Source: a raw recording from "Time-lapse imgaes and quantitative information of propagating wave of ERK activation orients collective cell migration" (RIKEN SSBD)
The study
The authors made fluorescence time-lapse recordings of MDCK (dog kidney epithelial) cells to study how ERK kinase activity relates to collective migration. The collection also includes a circular micropattern, myosin light chain (MLC) imaging, an ADAM10 inhibitor with DMSO control, and light-driven ERK activation.

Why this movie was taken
It is one field from a session that also imaged MLC-mCherry, a channel not available here; that these cells carry it is inferred. Live cells express EKAREV-NLS, a nuclear FRET biosensor of ERK activity. They occupy a horizontal band, inferred to be a patterned adhesive strip. Single panel, 60x oil objective. Hue is the FRET/CFP ratio on one fixed scale: blue = low (1.20 or less), through cyan, green and yellow, to red = high (2.05 or more). Brightness is FRET-channel intensity, not activity. Hue is unreliable in the haze outside nuclei and in a blurred spot above the band. Background was subtracted and a 1.5-pixel Gaussian blur applied before the ratio. Cell outlines are not marked. 0.49 µm per pixel, field about 250 µm wide; 241 frames, 3 min apart (archive-listed, no per-frame timestamps), 0 to 720 min. No drug or stimulus is recorded.

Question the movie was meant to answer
How does ERK activity vary between cells and over time in the band, and how, if at all, does it relate to nuclear movement?

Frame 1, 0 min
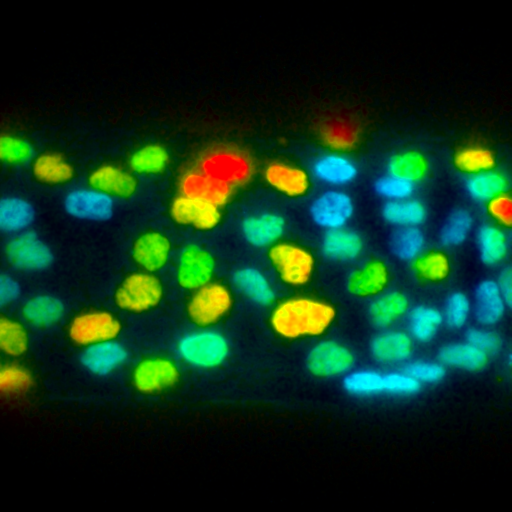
MDCK cells form epithelial sheets in which cadherin junctions couple neighbours mechanically, and here they fill a band that is probably a strip of adhesive substrate. Growth factor signalling through EGFR, Ras, Raf and MEK activates ERK; active ERK entering the nucleus phosphorylates EKAREV-NLS, which folds and raises FRET, while phosphatases reverse this. The ratio therefore reports the balance of kinase and phosphatase in each nucleus. In other MDCK work, stretch and shed EGFR ligands pass ERK activation from cell to cell, and ERK in turn promotes actomyosin contraction, so activity can travel as waves that steer migration. The movie tests whether such coupling arises here without a recorded stimulus.

At the start, ERK activity is strikingly uneven: nuclei near the top of the scale lie within a cell or two of nuclei near its floor. A tight cluster at one margin is the most active, and several large interior nuclei are also high. Where nuclei are smaller and packed more closely, most read low, perhaps because crowding relieves stretch, though exceptions there argue against density alone. Some margin nuclei are elongated along the border, suggesting that the edge confines them. One frame cannot distinguish a passing wave from isolated pulses or lasting differences, nor show movement.

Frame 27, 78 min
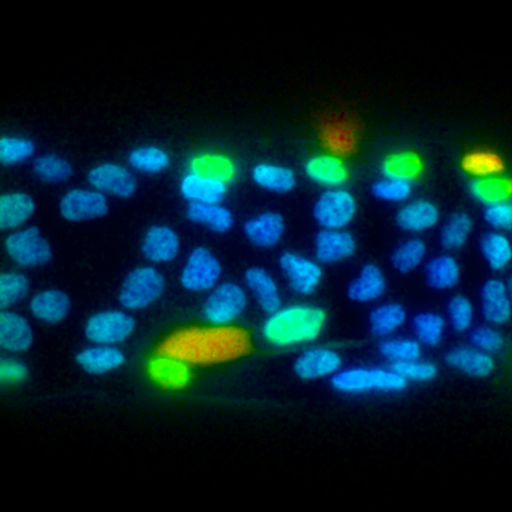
Most interior cells switch ERK activity off almost together. The fall is largely complete by about 27 min, and they then stay near the biosensor's floor, so phosphatases probably outpace a declining upstream input. Much of the initial unevenness was therefore transient. The broad decline could be the tail of an earlier wave or recovery from handling; it involves little nuclear displacement.

Cells along the upper margin behave differently. The outermost cell of the active cluster declines later than its inner partners. A low margin cell fires by 39 min, its neighbour along the edge strengthens by 51 min, and both then subside. That order fits local relay, but independent pulses remain possible.

Near the lower margin, one cell's signal rises and then, by 78 min, fills an elongated body with a thin process. Its nuclear envelope has probably broken down for mitosis, releasing the sensor into the cytoplasm. Because mitotic CDK1 can also phosphorylate EKAREV, its high ratio need not mean ERK activity.

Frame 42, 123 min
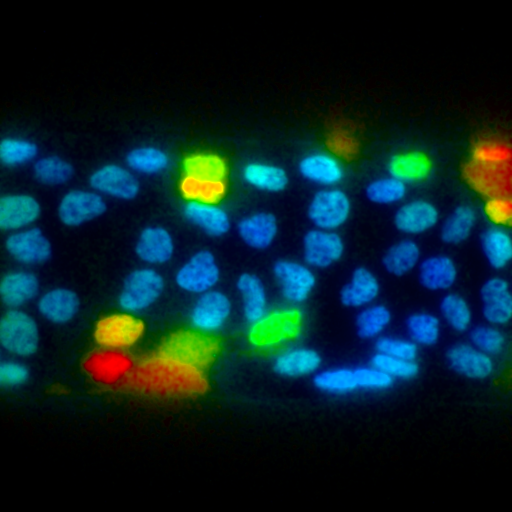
Activity now spreads step by step between touching cells at two sites, each beside a cell that has probably entered mitosis, while most of the interior stays quiet. Next to the lower cell with released sensor, its small neighbour climbs until 108 min and itself loses nuclear confinement by 114. A nearby margin cell jumps between 105 and 111 min, and the cell inward of it joins by 123. At the opposite margin near the field's end, a third cell releases its sensor by about 105 min, and the cells above and below it fire at 117-123. Relay by shed EGFR ligand or by pulling fits this order, but some adjacent cells stay low. In mouse skin, bursts of spreading ERK activity are likewise associated with cell division (PMC4337632), although cause is not shown here.

The mitosis reading holds up: after about 45 min near 1.86, the first cell's ratio starts to fall by 120-123 min, as loss of CDK1 activity at mitotic exit would predict. No chromosome plate or daughter nuclei are visible yet, and the ratio in the diffuse bodies is not clean ERK activity.

The first cell retracts its process and shortens, and nuclei on both sides shift about 3-9 µm toward it, probably drawn in by contraction. Many of these are low in ERK, so moving does not require a nucleus's own activation. Elsewhere on the upper margin, one cell dims and reactivates, and its inner partner fires after 114 min.

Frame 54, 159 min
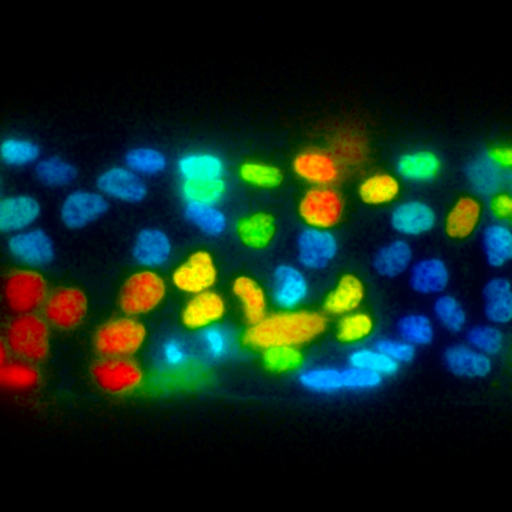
ERK activation now recruits whole neighbourhoods. Lower-margin cells at one end reach the top of the scale by 129 min; inward neighbours follow over the next 24 min, and the adjoining interior by 159. A separate cluster lights along the opposite margin. Cells rise within 6 to 12 min but fade more slowly, as the upper pair does. This order supports relay by ligand or pulling, yet some adjacent cells stay low, perhaps refractory or unloaded.

The first lower diffuse cell divides: its ratio falls from 120 to 129 min as it splits into two lobes, and two compact bodies gather the sensor by 147, as CDK1 loss and nuclear re-formation would predict. Its small neighbour and the third diffuse cell, at the opposite margin, stay high until about 150 and then drop together, so they are probably leaving mitosis too. A central cell loses nuclear confinement between 144 and 147 min, probably entering mitosis, and several neighbours activate afterward, though the one below fired by 135. Nuclei on one side shift toward it by up to about 9 µm over the interval, the two largest movers mainly after 141 min, while the nucleus below was already moving that way. Some stay low, so ERK activation and displacement overlap without being obligatorily coupled.

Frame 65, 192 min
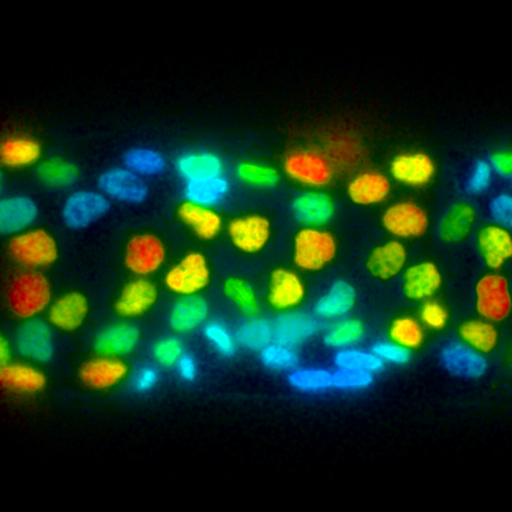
A wave of ERK activation now crosses the band: pairs at the upper margin fire by 165 min, the next interior cell by 171, its neighbour by 174-180, and cells near the lower margin by 180-186. That is roughly 3 µm/min, consistent with cell-to-cell relay rather than a simultaneous stimulus. Cells that fired earlier, in the lower interior and upper centre, fade as phosphatases regain control, so active and recovering territories swap. Some low cells are still skipped, which suggests that neither contact nor time alone guarantees firing.

The central diffuse cell holds a high ratio until 180, then drops and splits into two lobes by 192, as CDK1 loss at mitotic exit predicts. The small lower diffuse cell completes its division, splitting into two dim, low-ratio lobes by 162 and yielding compact bodies by 180. A compact low-ratio nucleus also re-forms from the diffuse cell at the opposite margin. One daughter of the first lower division fires at 171-177 min, less than an hour after its parent left mitosis, so a newborn cell can already respond.

Many nuclei in one half shift 3-7 µm in the same direction along the band, silent margin nuclei included, so displacement remains partly passive, probably transmitted through junctions.

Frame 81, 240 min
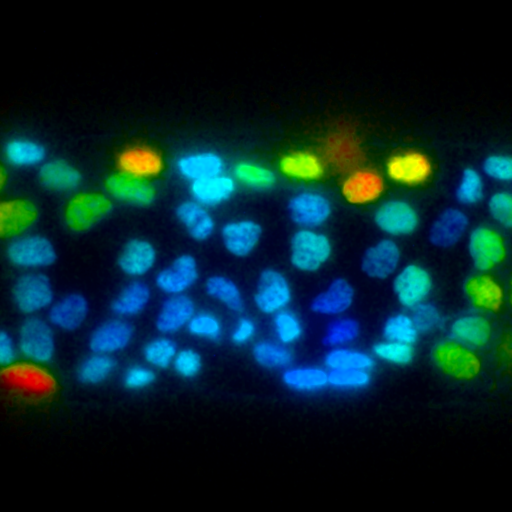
ERK activity shuts down across most of the interior, but in sequence. Lower interior cells are near the floor by 216 min, those above follow by 231-240, and most fall smoothly over 20-40 min, as expected if phosphatases outlast a brief input. The upper margin trio stays high longer, perhaps because edge cells receive more sustained input.

Previously low cells now take their turn at one end. Two fire by 201 min, the next inward cell by 207, its neighbour by 216, and the last margin cell only by 240. This suggests earlier skipping was delay rather than permanent insensitivity. One lower-margin cell refires by 231 among quiet neighbours, so not every pulse needs visible relay.

The central division yields two compact, low-ERK daughter nuclei by 216. Another small nucleus, just after firing, shrinks by about a third, crumples and spills its sensor by 201 while its ratio falls. That sequence fits a dying cell better than mitotic entry. Adjacent cells fire at about 195-207 min; in MCF10A epithelium apoptotic cells set off ERK waves (PMC11308913), but a wave was already passing here.

Central nuclei shift roughly 3-5 µm along the band while ERK falls, so movement does not require rising activity.

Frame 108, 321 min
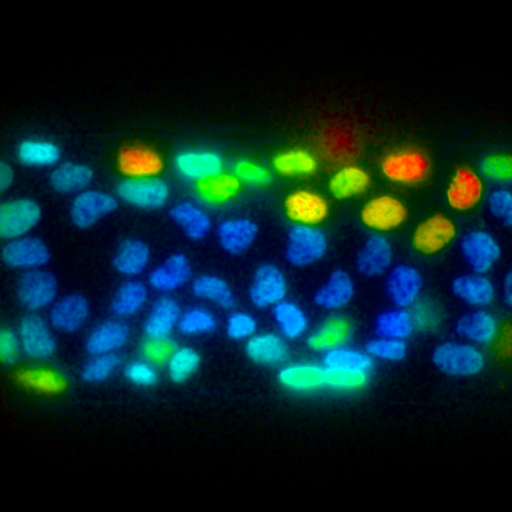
ERK activity restarts from both margins while the deep interior stays near the biosensor's floor. The upper margin trio partly recovers by 267 min, then its two outer cells refire by 282 and their partner by 294. Two second-row cells follow by 306 and two cells farther along the band by 321, so the sequence fits relay spreading inward and sideways. It stops after about two rows, perhaps because deeper cells are refractory or receive too little ligand or pull.

At the lower margin, one cell fires by 252, two touching neighbours by 267 and an inward cell, more weakly, by 282; all four are daughters of the two lower divisions, so newborn neighbours pulse as a group before fading. A second lower group starts around 294, skipping one flattened neighbour. Phosphatases meanwhile silence the interior cells active at 240.

One late-firing upper cell drifts about 6 µm, mostly along the band, between 240 and 306 while still low, then activates by 321. Movement therefore precedes its pulse; stretch could be the trigger, but silent nuclei drift too. The nucleus that spilled its sensor rounds into a compact body by 267 and then blurs out of focus without yielding two daughters, which fits a dying cell being extruded better than mitosis.

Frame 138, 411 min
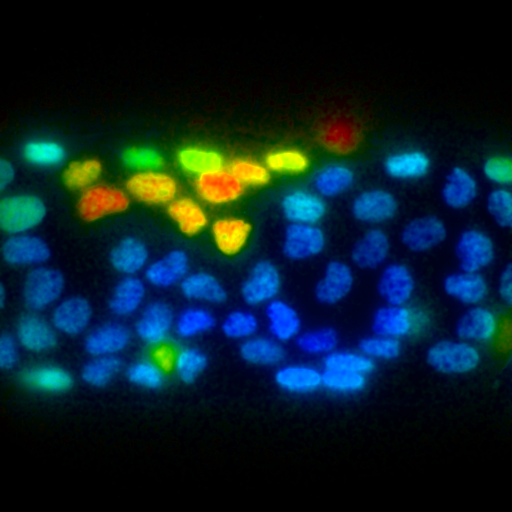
ERK activity launches a fresh wave from the upper margin after the previous round decays. Phosphatases return most cells active at 321 to low readings by 351-366. One margin cell fades only partly, then re-strengthens by 381 alongside its neighbour. Two second-row cells follow by 396, and more second-row cells, margin cells and two deeper cells by 411. This outward order, at roughly 1-2 µm/min, fits relay. The two deeper cells were skipped at 321, so depth alone does not block firing. Several others refire about 115-140 min after their previous onset, so any refractory period there is shorter than that.

A smaller relay runs inward from the lower margin between 336 and 366, then dies out. One small, angular lower cell stays mid-scale without recruiting its neighbours; it may be stressed or dying.

Nuclei on both sides drift 3-6 µm toward the wave's source, mostly before activating, while a silent nucleus drifts similarly. In other MDCK sheets cells move against ERK waves (PMC6387119); here pull could precede firing, but causality remains unproven.

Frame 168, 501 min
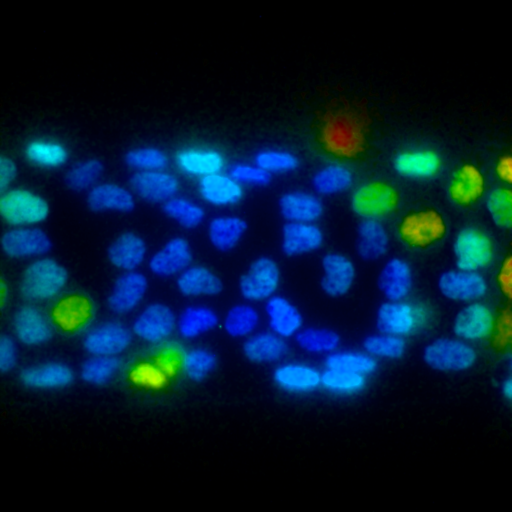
The wave launched at 411 min splits into two relays while its source recovers. One arm takes in two more interior cells by 426 min. A second reaches inner cells farther along the band by 426, their neighbour by 441, two deeper nuclei by 456 and, weakly, another by 486, roughly 2 µm/min. At the opposite end, two large cells fire by 426, the next by 441 and a lower one only by 486. The most central lower cells remain silent, so the signal fades before crossing everywhere.

Three source cells pulse again, more weakly, by 471, without recruiting the recently active cells below, perhaps because these are still desensitized. A separate round starts at an upper-margin cell by 456 and spreads inward by 501, firing a cell the first relay skipped.

The angular lower cell falls by 456, then rises again after its neighbour fires at 471, weakening my stressed-or-dying suggestion. Active and silent nuclei both drift only about 2-5 µm, so these pulses do not demand large displacement.

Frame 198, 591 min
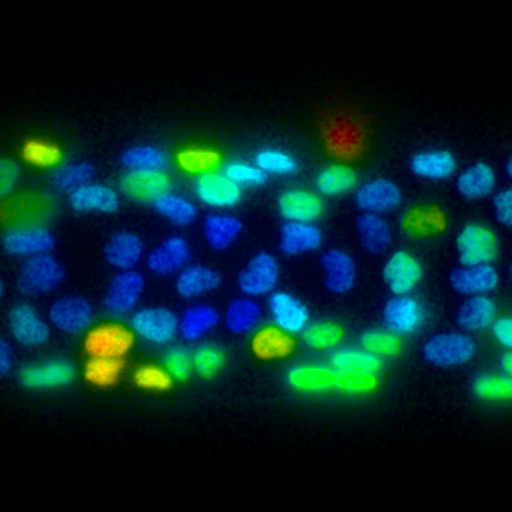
Three ERK relays now run along the margins while the deep interior stays low. The strongest starts at one end: two inner cells reach the top of the scale by 516 min, the cell below by 531, its neighbour along the band by 546, the lower-margin trio by 576 and the next interior cell by 591, about 1.3 µm/min. Its source is mostly quiet by 591, as expected if phosphatases overtake a brief input. An upper-margin relay runs the opposite way along the band, at about 2 µm/min from 516 to 561. The third lights a lower-margin group at the far end after 561.

Two flattened lower-margin nuclei shift about 7 and 4 µm toward the oncoming wave. About half of the larger shift comes before firing, starting some 20 min ahead while ERK is still low, and the rest as it activates. This fits cells moving against ERK waves in other MDCK sheets (PMC6387119), and perhaps pull reaching them ahead of the front. But one large cell fires strongly with little displacement, so activation does not ensure movement.

A large cell near the opposite end becomes diffuse by 546, probably entering mitosis; nearby low-ERK nuclei drift up to 8 µm toward it, perhaps pulled.

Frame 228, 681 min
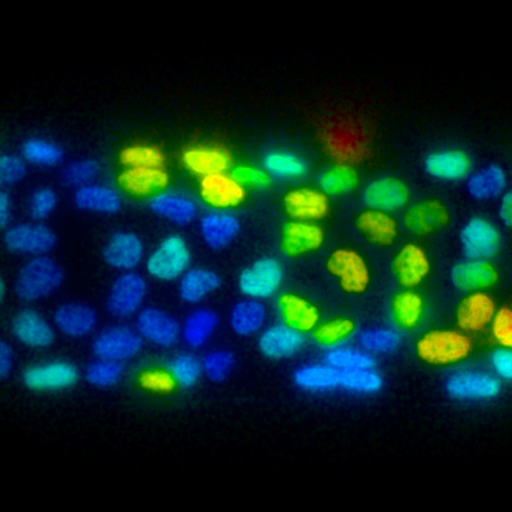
ERK waves from both margins now converge in the deep interior, where much of the lower part had been silent for hours. One leaves the lower-margin cluster active at 591 min, takes its inward neighbours by 606-621 and reaches mid-band cells by 636, at nearly 2 µm/min. A smaller upper relay enters the same region, lighting a second-row cell by 600 and the next one inward by 615. Another wave starts at the upper margin near one end by 621, then advances about one row per 15 min to reach lower cells by 681, roughly 1.7 µm/min. By 651 a deep nucleus between the fronts jumps from near-floor to high. Converging ligand or pull may explain why this relay penetrates so far.

Phosphatases silence the first wave's trail. The lower-margin trio active at 591 stays low, perhaps desensitized or simply not yet reached, though several nearby cells refire about 80-105 min after their last onset. Another upper-margin group fires by 681.

Several nuclei drift 3-5 µm toward the upper source's end, but the largest shift, about 10 µm, belongs to a lower-margin cell whose ERK is falling or low, so movement again does not require activation. The diffuse cell divides into two low-ratio daughters by 621, confirming mitosis.

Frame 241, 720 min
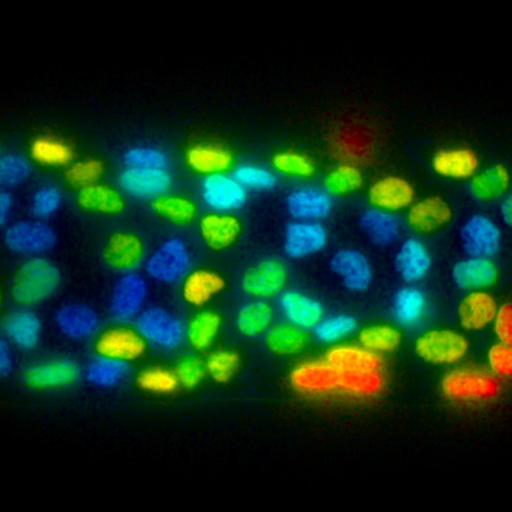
The converging ERK waves now break into several relays, so the band ends as a shifting mosaic of firing and recovering cells. Deep lower cells fire by 687 min, their neighbours toward the opposite end by 702-708, and another cell by 714, roughly 1-2.5 µm/min, although some cells beside this path stay silent. An upper relay turns inward, firing second-row cells by 693-702 and deeper ones by 702-714. The lower-margin trio, still low at 681, follows inner neighbours: one cell by 702, the flattened pair by 714. That favours delay or temporary desensitization over lasting insensitivity.

Mid-band cells active at 681 shut down broadly from the upper row inward, but pulse length varies: one second-row cell fades about 33 min after firing, before neighbours lit half an hour earlier, whose pulses last over 70 min. Phosphatases do not therefore simply clear cells in the order they were lit. Along the upper margin, several cells fade only partway by 693 and refire by 702-714, some 60-70 min after their previous onset, so any refractory period there is no longer than that.

Most nuclei move less than 3 µm despite strong firing, while one nucleus with a low, barely changing ratio shifts about 4 µm. Activation and displacement thus remain loosely coupled; causality would need perturbation and the unavailable MLC channel.

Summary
MDCK cells in this band fire brief ERK pulses. EKAREV-NLS reports each nucleus's kinase-phosphatase balance; in other MDCK work, shed EGFR ligand and stretch pass activation between neighbours, and ERK-driven contraction can feed back. Activity starts uneven at 0 min and falls across most of the interior by about 27 min. Neighbouring cells then fire in sequence: small groups beside mitotic cells by 123 min, whole neighbourhoods by 159, and a band-crossing wave at 165-186, about 3 µm/min. Most of the interior shuts down by 240 min. Later rounds often begin at the margins (282-321, 381-411, 516-591 min), usually advance at 1-2 µm/min and often die before reaching deep cells, which are still mostly low at 501. Waves from both margins converge there by 651-681 min, and by 720 the band is a mosaic of firing and recovering cells. Cells typically rise within minutes and recover over tens of minutes, probably as phosphatases overtake a brief input. Several cells divide along the way, and one probably dies near 200 min.

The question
The movie answers the first part clearly: ERK activity is heterogeneous, pulsatile and often spreads in order between neighbours. The frames at 0, 159, 321, 501 and 720 min show the changing territories; the intervals 165-186 and 606-681 show spread best. It answers the movement part only partly. Some nuclei drift toward an approaching wave before or during activation (240-321, 366-411, 546-591 min), but silent nuclei drift too, the largest shift near 681 min belongs to a cell with falling or low ERK, and strong firing by 720 involves mostly under 3 µm of movement. Coupling is therefore loose at best. Without perturbation or MLC, causality stays open.

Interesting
1. Margin cells repeatedly start relays (282, 381, 516 and 621 min). Edge tension or altered ligand exposure could lower their threshold. I am moderately sure of the bias, not its cause, and waves may enter from outside the field. Mapping first-firing cells in wider fields and strips of different widths, with EGFR or myosin inhibition, would test it.

2. Dividing cells hold a high ratio after releasing the sensor, for about 35-60 min, then form low-ratio daughters (about 144-216 min in the central cell), while some neighbouring nuclei shift toward them. CDK1 probably contributes to the ratio, and rounding may pull on neighbours. Two of the first relays, at 108-123 min, begin beside such cells, and the four daughters of the two lower divisions pulse as a group at 249-282. In mouse skin, spreading ERK bursts also accompany division, at about 1.5 µm/min (PMC4337632). Division is well supported; the explanations are tentative. Chromatin and membrane markers, a phosphosite-mutant sensor and junctional tension measurements would help.

3. Responsiveness varies: some upper-margin cells refire 60-70 min after their previous onset by 714 min, having faded only partway, while other cells refire after 80-140 min and a lower-margin trio skipped at 681 fires by 702-714. Receptor desensitization or uneven input could explain this; confidence is moderate. Paired light-driven pulses at Raf and at EGFR, with varied intervals, would locate the limiting step.

